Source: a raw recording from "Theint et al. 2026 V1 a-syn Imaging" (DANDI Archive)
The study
Lewy body dementias involve alpha-synuclein aggregates in cortical neurons and impaired visual perception. Thy1-jRGECO1a mice were injected in primary visual cortex (V1) with alpha-synuclein pre-formed fibrils, which seed aggregates, or a control solution, and imaged awake through a cranial window over the following months.

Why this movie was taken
It is one of many recordings collected to compare spontaneous and visually evoked activity, not chosen for its content. Awake, head-fixed mouse 600, upper layers of V1, 2 months after injection; fibrils or control is not stated. Two-photon imaging of jRGECO1a, a red calcium indicator that brightens when neurons and their processes fire; it does not report aggregates. Left: fluorescence, fixed contrast. Right: same field, dF/F above each pixel's 30th percentile, smoothed, black 0% to white +93%; faint flickering grain is photon noise. By protocol, gratings drifting in one of 8 directions were shown to the opposite eye for 1 s, with 3 s of gray between; onsets and directions are not in the file. A 59.6 s excerpt: 150 frames, each averaging four 10 Hz frames (0.4 s per frame). Rigidly aligned; motion in depth remains, bleaching uncorrected. Pixels 1.1 µm; view may be rotated or mirrored.

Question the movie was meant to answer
Which cells in this field change in fluorescence during the grating session, when, and how strongly?

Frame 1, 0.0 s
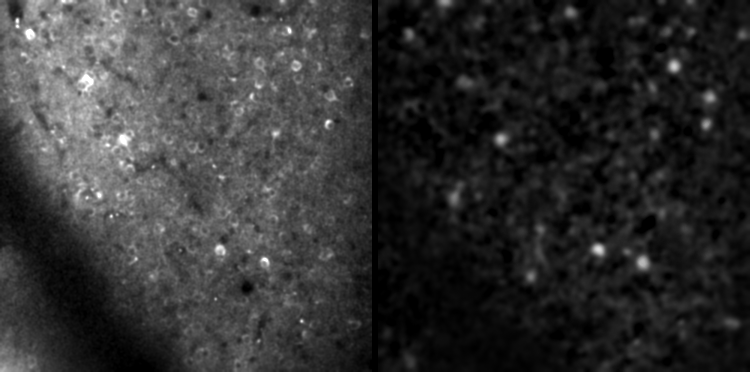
The tissue is upper-layer primary visual cortex, where excitatory neurons receive visual input relayed through thalamus and layer 4 along with local, feedback and arousal-related signals. The Thy1 promoter drives jRGECO1a mainly in pyramidal neurons. When they spike, calcium enters through voltage-gated channels and the indicator brightens, then fades quickly: in other Thy1-jRGECO1a mice, V1 cells lose half their signal in about 0.11-0.18 s after a grating (PMC6181368). A 0.4 s frame therefore reports summed recent firing, not single spikes, and a cell that stays bright over several frames is probably still spiking. Many somata appear as rings because the indicator fills cytoplasm around a dimmer nucleus; the haze between them is neuropil, mixed dendrites and axons. The broad dark band is probably a large surface vessel shadowing the tissue, and the small dark holes are probably vessels in cross-section.

Drifting gratings should recruit neurons tuned to the direction shown, and repeated presentations test how reliably each responds.

At this moment activity is sparse: about half a dozen scattered cells stand clearly above their own baselines, including two neighbours in the lower centre and three toward one side, while most somata stay near baseline and the neuropil is mildly raised. Resting brightness is not firing, since one of the brightest somata near the vessel side shows little dF/F, perhaps reflecting high expression or steadily raised calcium. Whether these cells are answering a grating or firing spontaneously cannot be told yet.

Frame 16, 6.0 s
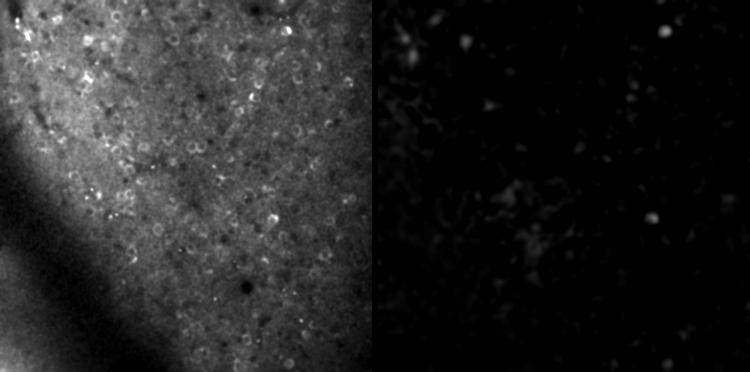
Active neurons turn over within seconds here, so the population signal passes from one small set to another. The two lower-centre neighbours active at first are near baseline by 1.6 s, but one of them fires again, strongly, at 2.4 s. A neuron nearer the vessel flares at 2.0 to 2.4 s, with signal extending into an attached process, probably a dendrite. Another neuron dominates from 3.2 to 4.0 s, is near baseline at 4.8 s, and is modestly raised again at 6.0 s, consistent with separate spike bursts, though depth motion could contribute.

The neuropil is broadly raised from 0 to 1.2 s and again at 4.8 to 5.2 s, weakly raised at 2.4 s, and low at 1.6 s, from 2.8 to 4.4 s and at 6.0 s. That roughly 4 s spacing matches the grating cycle, so these may be shared visual drive; arousal or movement could do the same. Many of the active somata differ between the two rises, as different preferred directions would predict. One neuron well away from the large vessel, however, flares in both, at 1.2 and 4.8-5.2 s, and is dark in between; a cell beside the small vessel hole does the same more weakly. These two are the first candidates for grating-driven cells. The strong single-cell bursts between the rises are possibly spontaneous or delayed responses.

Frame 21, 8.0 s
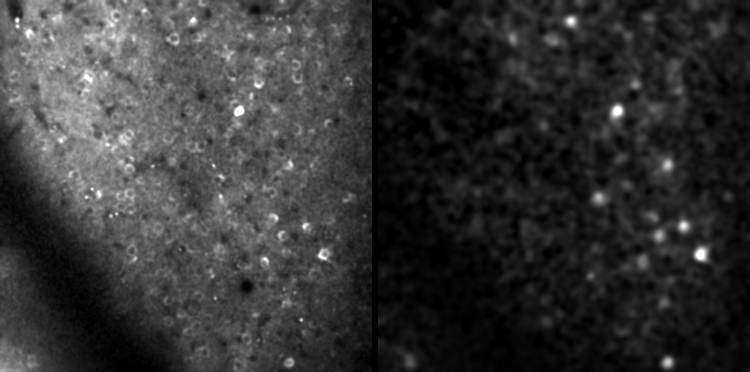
Two different sets of neurons fire in turn, about 1.6 s apart. At 6.4 s a cluster on the side away from the vessel brightens together, joining a neighbour already active at 6.0 s. Another strongly active structure, elongated and perhaps a soma with its process, lies far across the field. Most of this set fades over the next second, longer than the indicator alone would take after one short burst, so a few later spikes probably prolong it; one clustered cell stays raised through 7.2 s. At 7.2 s a neuron above the small vessel hole flares and is dimmer but still active one frame later.

At 8.0 s a mostly new set lights up, two cells especially strongly; one of the set was only faintly raised at 7.6 s. The neuropil rises broadly with them, suggesting shared input, possibly a grating recruiting cells with a different preferred direction. However, the weaker neuropil rise at 6.4 s and the 3.2 s gap from 4.8 s weaken the earlier case for a 4 s rhythm in the neuropil. Arousal, spontaneous co-firing or depth motion remain plausible.

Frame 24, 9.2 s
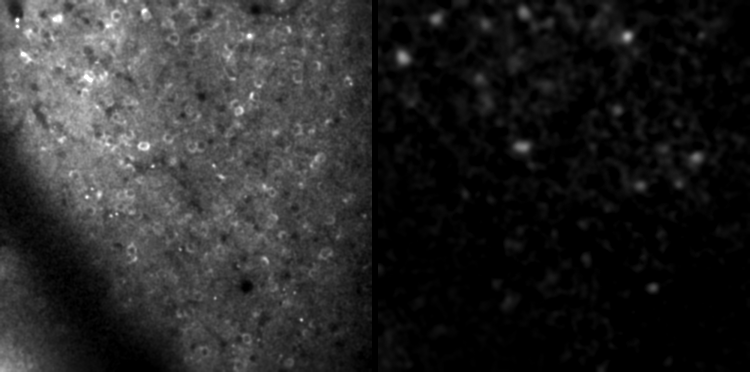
The group that lit up together at 8.0 s falls silent and activity passes to other neurons, now without a strong shared rise. The neuropil drops within one frame, so the common input was brief: shorter than a 1 s grating, though perhaps an onset response.

The two strongest cells fade differently. The one farthest from the vessel loses most of its signal by 8.4 s, as this fast indicator would when spiking stops, while the upper-central neuron dims stepwise and is still faintly raised at 9.2 s, probably reflecting a few later spikes. A neighbour of the first brightens at 8.4 s as the others fall, which argues against simple loss of focus.

Another neuron, faint at 8.4 s, peaks strongly at 8.8 s. It also fired at 0.8-1.2 s, and with it returns the neuron that flared at 1.2 and 4.8-5.2 s. These cells thus keep close to 4 s spacing although the neuropil shows no rise of its own at 8.8 s, so grating drive is becoming more likely for them, with the signal in a few cells rather than the whole patch. By 9.2 s several cells at the end of the field above the vessel become active, and one mid-field soma has brightened over two frames; that later, staggered firing could be spontaneous or late responses.

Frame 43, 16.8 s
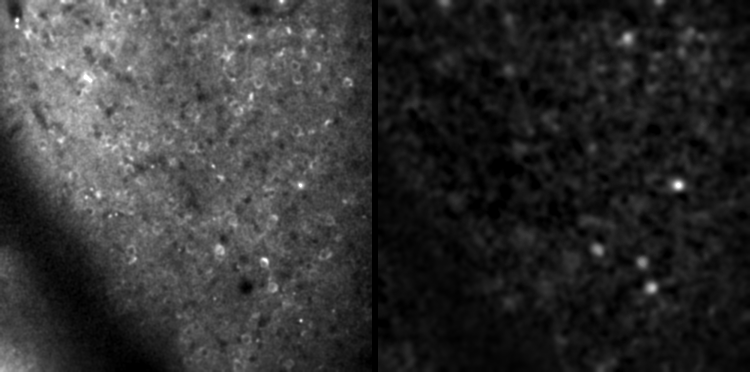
Several neurons now fire repeatedly, some of them at about the grating interval, so activity is no longer only turning over. The cell that flared at 1.2, 4.8-5.2 and 8.8 s fires again at 13.2 s, just as the neuropil peaks, and again at 16.8 s, when it dominates. Most other somata stay weak at 12.8-13.2 s, so widespread input recruits only a few cells strongly.

A small group of neighbouring neurons above the small dark vessel hole is also recruited repeatedly. One soma is moderately active at 10.4 s, strong at 11.2 to 11.6 s, almost quiet by 14.4 s, and strongest at 16.0 to 16.4 s. Its partners change: a second neighbour fires with it at 10.8-11.6 s and again at 16.0 s, while a third fires alone at 12.4 s and joins at 15.2-15.6 s. These cells may share input or connections but differ in tuning or timing. Their roughly 5 s recurrence does not match the gratings.

Elsewhere, a neuron far from the vessel flares almost alone at 14.0-14.4 s with quiet neuropil. It was also active near 6.4 and 10.8 s, so it may belong to the same cycle at a later phase rather than firing spontaneously. Elongated signals beside the vessel could reflect depth motion.

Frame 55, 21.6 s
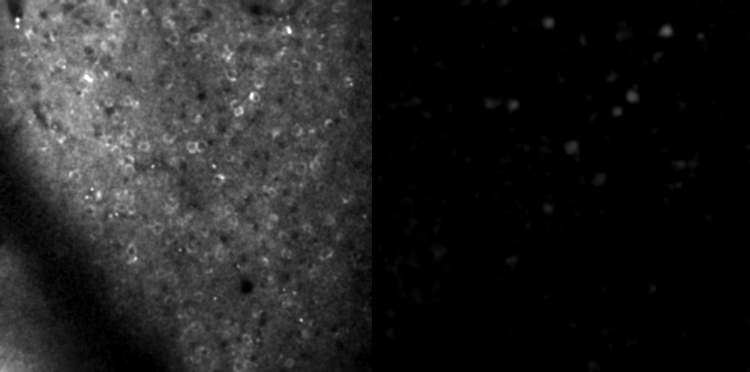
One neuron keeps firing at the grating interval. The cell that dominated at 16.8 s stays bright at 17.2 s, fades by 17.6 s, then flares at 20.8 s. With its earlier bursts at 1.2, 4.8-5.2, 8.8 and 13.2 s, it has now fired six times about 4 s apart, and the intervals between are nearly silent. That makes grating drive the best explanation for this cell. Answering every presentation although the direction changes implies broad tuning, or a response to onset. The neuropil peaks clearly near 17.2 s but lifts only slightly at 20.8 s, so the pooled signal follows the cycle less faithfully than the cell.

Most other firing spreads over time rather than in one synchronous burst. In the group above the vessel hole, the lowest cell falls silent while its two partners strengthen at 17.6 s; both are weak by 18.4 s. A scattered, mostly different set then fires strongly at 18.0 to 18.4 s as the neuropil falls, perhaps through late responses or recurrent input. Most fade by 19.2 s, but one neuron far from the large vessel is active through 20.0 s.

By 21.6 s the neuropil is quiet and several neurons, including a pair of neighbours, are modestly active. A mid-field cell from the 18.4 s set is among them, so its recurrence does not follow the same 4 s interval.

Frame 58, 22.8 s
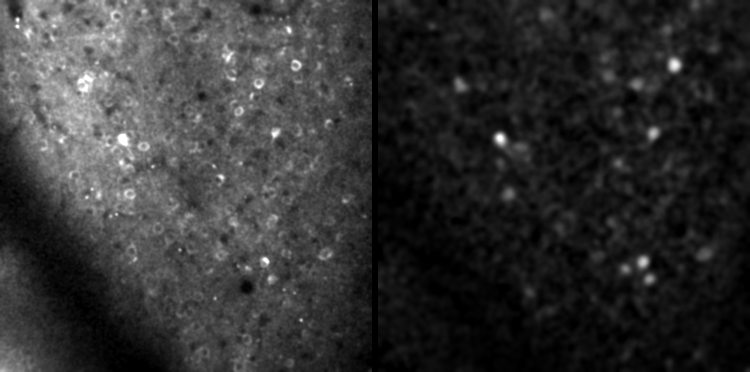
The network goes from near silence to a broadly shared rise, and new neurons then fire within it. At 22.0 s almost every soma and the neuropil sit near baseline; the neuropil lifts across the field at 22.4 s and stays raised at 22.8 s. One neuron on the vessel side and one far across the field flare within the last frame, while a third builds over two. Three neighbours around the vessel hole brighten together, probably the recurring group and consistent with shared input.

This rise comes about 2 s after the slot at 20.8 s, so one response per grating cannot explain both; arousal or movement could. A later response within each cycle is the other possibility: the neuron far from the vessel that fired near 6.4, 10.8 and 14.0-14.4 s is modestly raised again at 22.4 s. Depth motion probably contributes: a mid-field pair of ringed somata visible through 22.0 s disappears at 22.4 s, so that pair's modest "activity" at 21.6 s may have been partly a focus change. The flares from 22.4 to 22.8 s are safer as firing, because many neighbouring rings stay in view.

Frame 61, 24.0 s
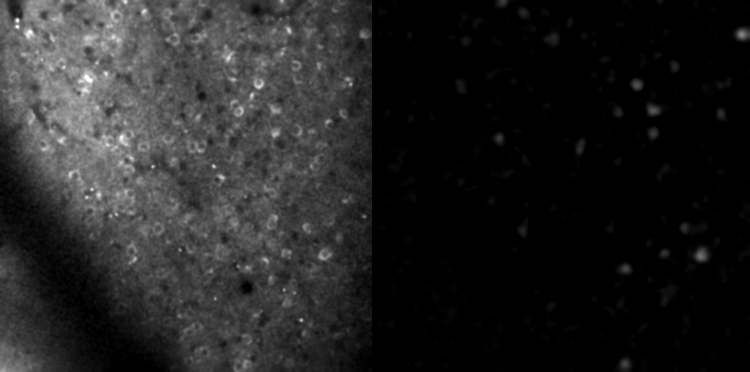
The broad rise that began at 22.4 s recruits a neighbouring trio of neurons in overlapping succession, then ends abruptly. The cell far from the vessel that flared at 22.8 s strengthens at 23.2 s as two neighbours join it. It fades by 23.6 s while the middle cell stays strongly active, so their spike bursts overlap but differ in timing. Shared input or local connections could do this; three cells do not establish a travelling wave.

The group above the vessel hole weakens by 23.6 s, while another neuron beside it strengthens and one at the far edge flares. The vessel-side neuron dims, then brightens again, probably through a second burst or a brief focus change.

By 24.0 s the neuropil and most somata have dropped together. This indicator can lose most of its signal within one frame, so the fall need only mean that firing stopped across the patch nearly at once, as it would if a common input ended. The mid-field pair lost at 22.4 s is clear again, so depth motion may add to both the rise and the fall, although the trio's staggered peaks favour real firing.

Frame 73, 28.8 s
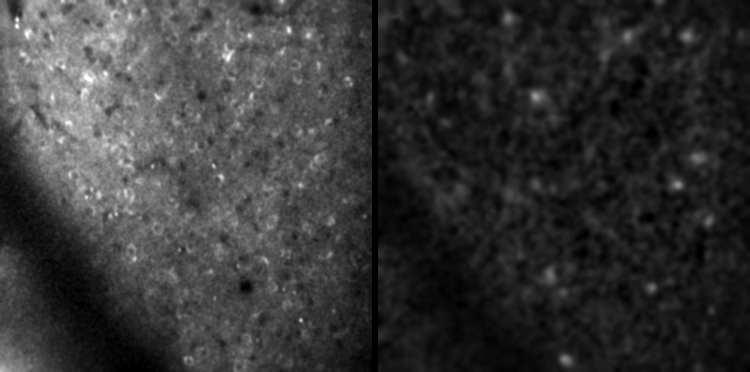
Individual neurons now fire in overlapping bursts of different lengths. One at the far end from the small vessel hole is raised by 24.8 s, strongest at 26.0 to 26.4 s and still active at 28.0 s, which suggests repeated spiking because one burst should decay sooner; its peak comes about 4 s after its weaker rise at 22.4 s. Another, far from the large vessel, is bright at 26.4 s, weak at 27.2 s while its adjacent neighbour stays active, then brighter still at 28.0 s. That opposite behaviour of touching cells favours real firing. A mid-field neuron active at 26.4 s is quiet by 27.2 s.

The neuron that has fired at every 4 s slot does so again, moderately near 25.2 s and more strongly at 28.8 s, so grating drive remains the best explanation for it. The neuropil rises at 24.8 s and, more strongly, at 28.8 s, but small rises near 26.4 and 27.6 s and the large one at 22.4 s fall off that schedule. The 28.8 s rise is also less secure: many ringed somata vanish and fall below baseline as the neuropil lifts, so the focus has shifted. The new V-shaped signal may be a process entering focus. Grating-linked movement or arousal could add to both rises.

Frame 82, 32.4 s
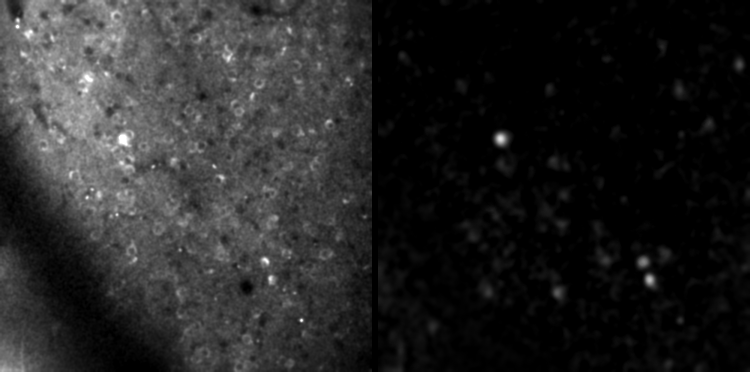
Firing passes again to a few strongly active neurons as the shared neuropil signal falls from 29.6 to 32.4 s. At 29.2 s the neuron that has kept 4 s spacing peaks for the eighth time and is dark by 30.0 s. A mid-field neuron nearer the large vessel rises at 29.2 s, peaks at 29.6 s and has roughly halved by 30.0 s, though many rings are blurred at 30.0 to 30.4 s, so the focus is unsteady.

The group above the vessel hole is recruited again, this time in a tight burst. One cell is strong at 30.4 s, and at 30.8 s its neighbour and a third neuron nearer the large vessel fire with it near the top of the display. The first cell dims by 31.2 s, fires again at 31.6 s, and at 32.0 s is joined by its lower partner; both are weaker at 32.4 s. Rings are clear by 31.2 s, so this second recruitment is safer as firing.

Another neuron builds from 31.2 to 32.0 s and lights a thin process, probably a dendrite carrying spike-driven calcium, that runs toward two bright spots. By 32.4 s the process is dark while the soma stays bright; thin dendrites can clear calcium faster, but a small focus change could also hide it.

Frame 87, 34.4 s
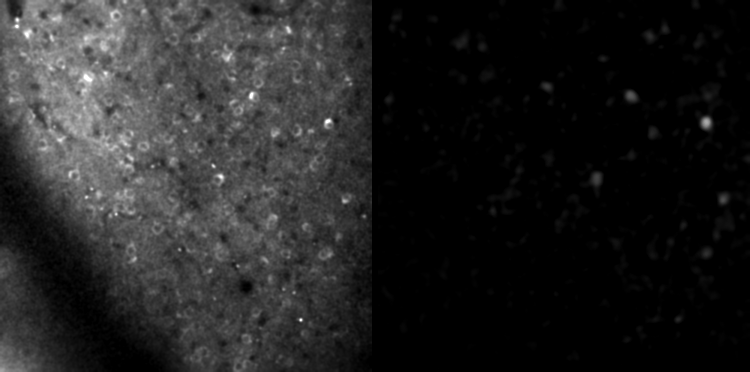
Shared input is weak at the next grating slot. The neuropil at 32.8 to 33.2 s recovers from its dip at 32.4 s but is no higher than at 31.2 to 32.0 s, so it does not give a clear field-wide response on schedule. The neuron that fired at each earlier slot is only faintly raised at 32.8-33.2 s, although a cell near the field edge that fired with it before, and the cell beside the vessel hole, rise modestly. Weaker drive from this direction, adaptation, a change of state or a slow loss of focus could all explain the fading response. One lower mid-field neuron flares at 32.8 s, remains active at 33.2 s and is nearly quiet by 33.6 s. The pair above the vessel hole has already gone dark, and the vessel-side neuron has dimmed and then fades out.

The neuropil falls within one frame by 33.6 s, which this fast indicator allows when firing stops, and the network stays almost silent through 34.0 s. At 34.4 s several neurons far from the large vessel brighten together over quiet neuropil. The strongest was already a clear ring at 32.4 s, which favours firing over its entry into focus. This late set could be delayed responses or spontaneous activity.

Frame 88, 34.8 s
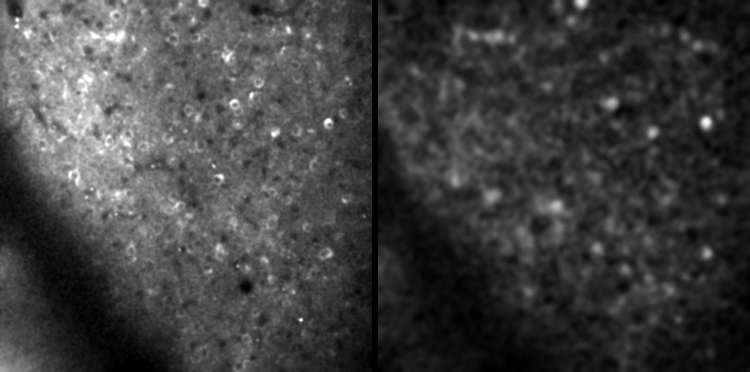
Widespread activity or a brain movement now lifts the whole field between scheduled stimuli. The neuropil, quiet at 34.4 s, rises at 34.8 s to its highest level so far, about 2 s after the slot at 32.8 s and well before the next one near 36.8 s. Like the rise at 22.4-22.8 s, this does not fit a single response per grating, so arousal or movement probably adds a second source of shared signal. The two rises are, however, about three cycles apart, so a later response within some cycles cannot be excluded.

Part of the change is a focus shift: beside the large vessel, one soma drops below baseline as its ring vanishes while another ring appears next to it, and the new elongated signal near the field edge may be a process entering focus.

Real firing probably continues in the late set. The strongest cell far from the vessel stays bright, and two others on that side, already visible as rings, strengthen. Meanwhile two members active at 34.4 s fade, so the set is changing membership, though the refocusing makes those losses less certain.

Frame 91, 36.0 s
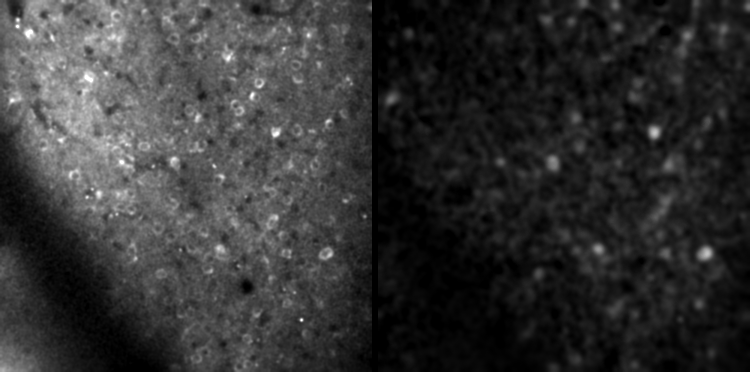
The shared rise between scheduled stimuli lasts more than a second, with brain movement still mixed in, and is subsiding by 36.0 s, when the neuropil has roughly halved but is not yet quiet. Two cells far from the large vessel carry the clearest firing. Both were already modestly raised at 34.8 s, strengthen at 35.2 s and hold up better than the neuropil. This favours sustained or repeated spiking over a purely field-wide signal. The former strongest cell drops back to a dim ring within one frame; its ring stays in view and the indicator is fast enough, so its burst probably just ended.

A mid-field soma shows branching processes at 35.2 s, probably dendrites, but they vanish by 35.6 s. Its neighbour is below baseline at the same time, so this may be a deeper or shallower neuron briefly entering the plane as much as a burst. Two other mid-field cells peak at 35.6 s and fade, and a different neuron is raised at 36.0 s, so participation again turns over.

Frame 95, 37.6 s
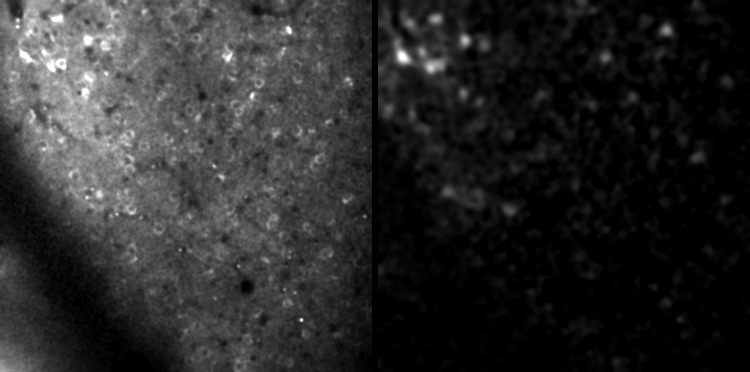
The shared input expected near 36.8 s does not show in the neuropil, which stays low and flat from 36.4 s, and most neurons fall silent. A few cells that fired at earlier 4 s slots do rise modestly between 36.8 and 37.6 s, among them the one beside the vessel hole and, faintly, the neuron with the longest run. A weakly effective grating could thus reach a handful of cells without lifting the patch. The cells active at 36.0 s mostly fade over one or two frames, as expected after short bursts. A neuron at the field edge above the vessel and one in mid-field peak at 36.4 s; the mid-field cell is still raised at 36.8 s.

By 37.6 s a compact cluster above the large vessel lights up strongly, after two of its members brighten at 37.2 s, while the rest of the field stays quiet. Shared local input could recruit these neighbours together. However, new somata appear there from 36.8 s onward, so a tilt or local depth shift has probably brought other bright cells into focus. Continued firing is possible, but this cannot yet be counted as a synchronous burst.

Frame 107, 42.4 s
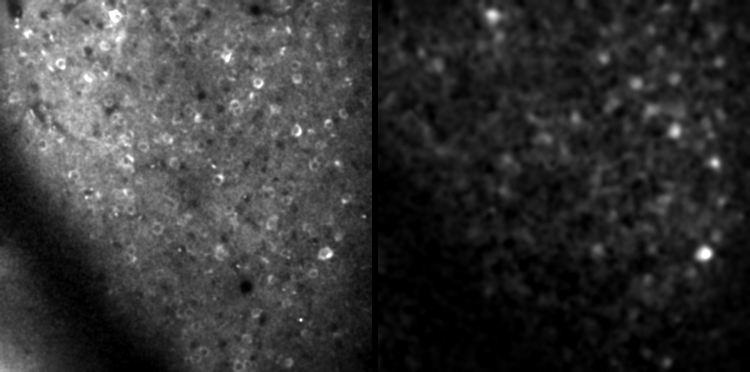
The cluster above the large vessel is gone by 38.0-38.4 s, its bright somata lost along with their dF/F, which strengthens a focus shift or tilt over a synchronous burst. Firing then passes to scattered neurons far from that vessel: at 38.8 s two neighbours, a far-side cell and one near the vessel hole flare together with a modest neuropil rise. The strongest of the pair stays active through 39.6 s while its neighbour weakens, and another cell is modestly raised from 39.2 to 40.0 s.

At 40.8 s the neuropil is again only weakly raised, with almost no strongly active somata. That is on the 4 s schedule but is thin support for grating drive. The field goes quiet at 41.6 to 42.0 s, then neuropil and several cells rise together at 42.4 s.

Some neurons are recruited again. The far-side cell, active at 35.2-36.0 s, fires at 38.8 s, is quiet at 40.8 s, begins to rise at 41.6 s and is the strongest at 42.4 s. Its ring stays visible throughout, so this is real spiking. Its bursts, and the shared rises at 34.8, 38.8 and 42.4 s, are about 4 s apart and roughly 2 s off the earlier slots. A second, later response to each grating would do this; repeated arousal or movement linked to the stimulus is also possible.

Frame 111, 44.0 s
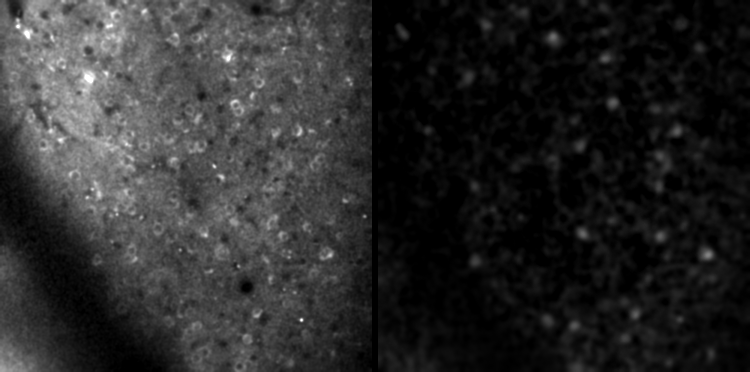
The shared rise of 42.4 s ends within about a second, and firing passes to a few local cells over quiet neuropil. Neuropil activity is already falling at 42.8 s and low by 43.2 s. The strongest neuron, at the far side, drops to about half its peak by 43.2 s but then holds that level to 44.0 s. One burst should have decayed well before then, so it probably keeps spiking at a lower rate.

A neuron above the vessel hole, barely raised at 42.4 s, flares at 42.8 s and largely fades by 43.6 s. Farther from the large vessel, three close neighbours peak at different times: one is strong at 42.4 s, dims and partly recovers at 43.6 s; a second peaks around 43.2 s; the third appears only at 43.6 s and is gone a frame later, like a short burst. Their opposing changes favour separate firing, perhaps through local connections, over simple loss of focus.

Elsewhere some rings fade as others appear, so depth motion still contributes. By 44.0 s only a few cells are weakly active.

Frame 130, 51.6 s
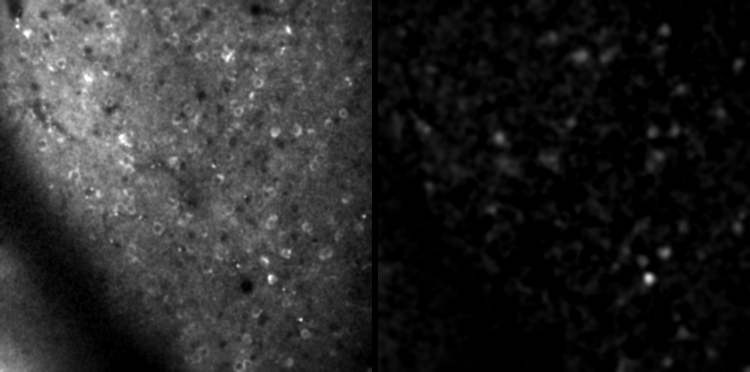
Shared activity returns at 46.8 s, about 4 s after the last broad rise, and continues on and off to 48.0 s, recruiting several neurons very strongly. A neuron far from the large vessel leads, near the top of the display at 46.8 to 47.2 s. Two cells beside the small vessel hole build from 47.2 s and peak at 48.0 s with one in mid-field. A thin curved process, probably a dendrite, lights up with them. All three have faded by 49.2 s, when the leading neuron fires again; its soma stays visible, favouring real firing.

The earlier 4 s slots are weak in the neuropil: it is only modestly raised at 44.4-44.8 s and low at 45.2 s. At 49.2 s, however, several cells that kept that 4 s spacing before, including the long-running neuron and the one beside the vessel hole, rise together moderately. Gratings may therefore still drive them, while the larger rise at 46.8-48.0 s could be a later visual response, arousal or movement.

At 46.0-46.4 and 49.6-50.4 s, signal is concentrated on the large-vessel side while the opposite side falls silent and new rings appear, so a tilt or depth shift probably recurs, as at 37.6 s.

From 50.8 to 51.6 s the lower strong cell beside the hole is active again, without its former upper partner. Selective recruitment could explain this, though refocusing also contributes.

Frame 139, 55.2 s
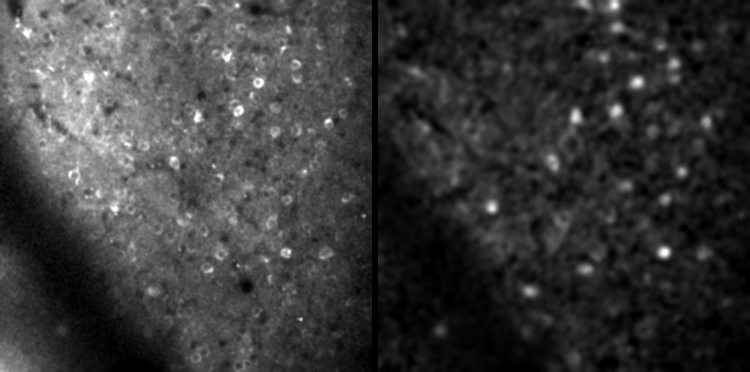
The network goes from near silence to the broadest recruitment of recent seconds. From 52.4 to 53.2 s the neuropil is low, although the 4 s series predicted a rise then, so the pooled signal is a weak guide to that series. Beside the large vessel, a soma with V-shaped processes brightens at 52.8 s while its end of the field alone stays raised. The same structure came and went with the tilt at 50.0 s, so it has probably moved into focus rather than fired.

The neuropil is up by 53.6 s and higher still at 55.2 s, outlasting a 1 s grating. Arousal or movement, perhaps with visual drive, fits better. A mid-field soma and its attached process, probably a dendrite, are active at 53.6 and 54.0 s, then fade.

Two neighbours farther from the vessel fire in turn, one strongest at 54.0 s and the other at 54.4 s, and both are bright at 55.2 s. Their rings stay visible, favouring real repeated spiking. A third nearby cell is brighter still at 54.8 s. Beside the vessel hole, the lower cell flares at 54.0 s, but a different cell above it dominates at 55.2 s; the lower soma has dimmed in view, so refocusing may contribute to this switch and to some of the many newly bright somata.

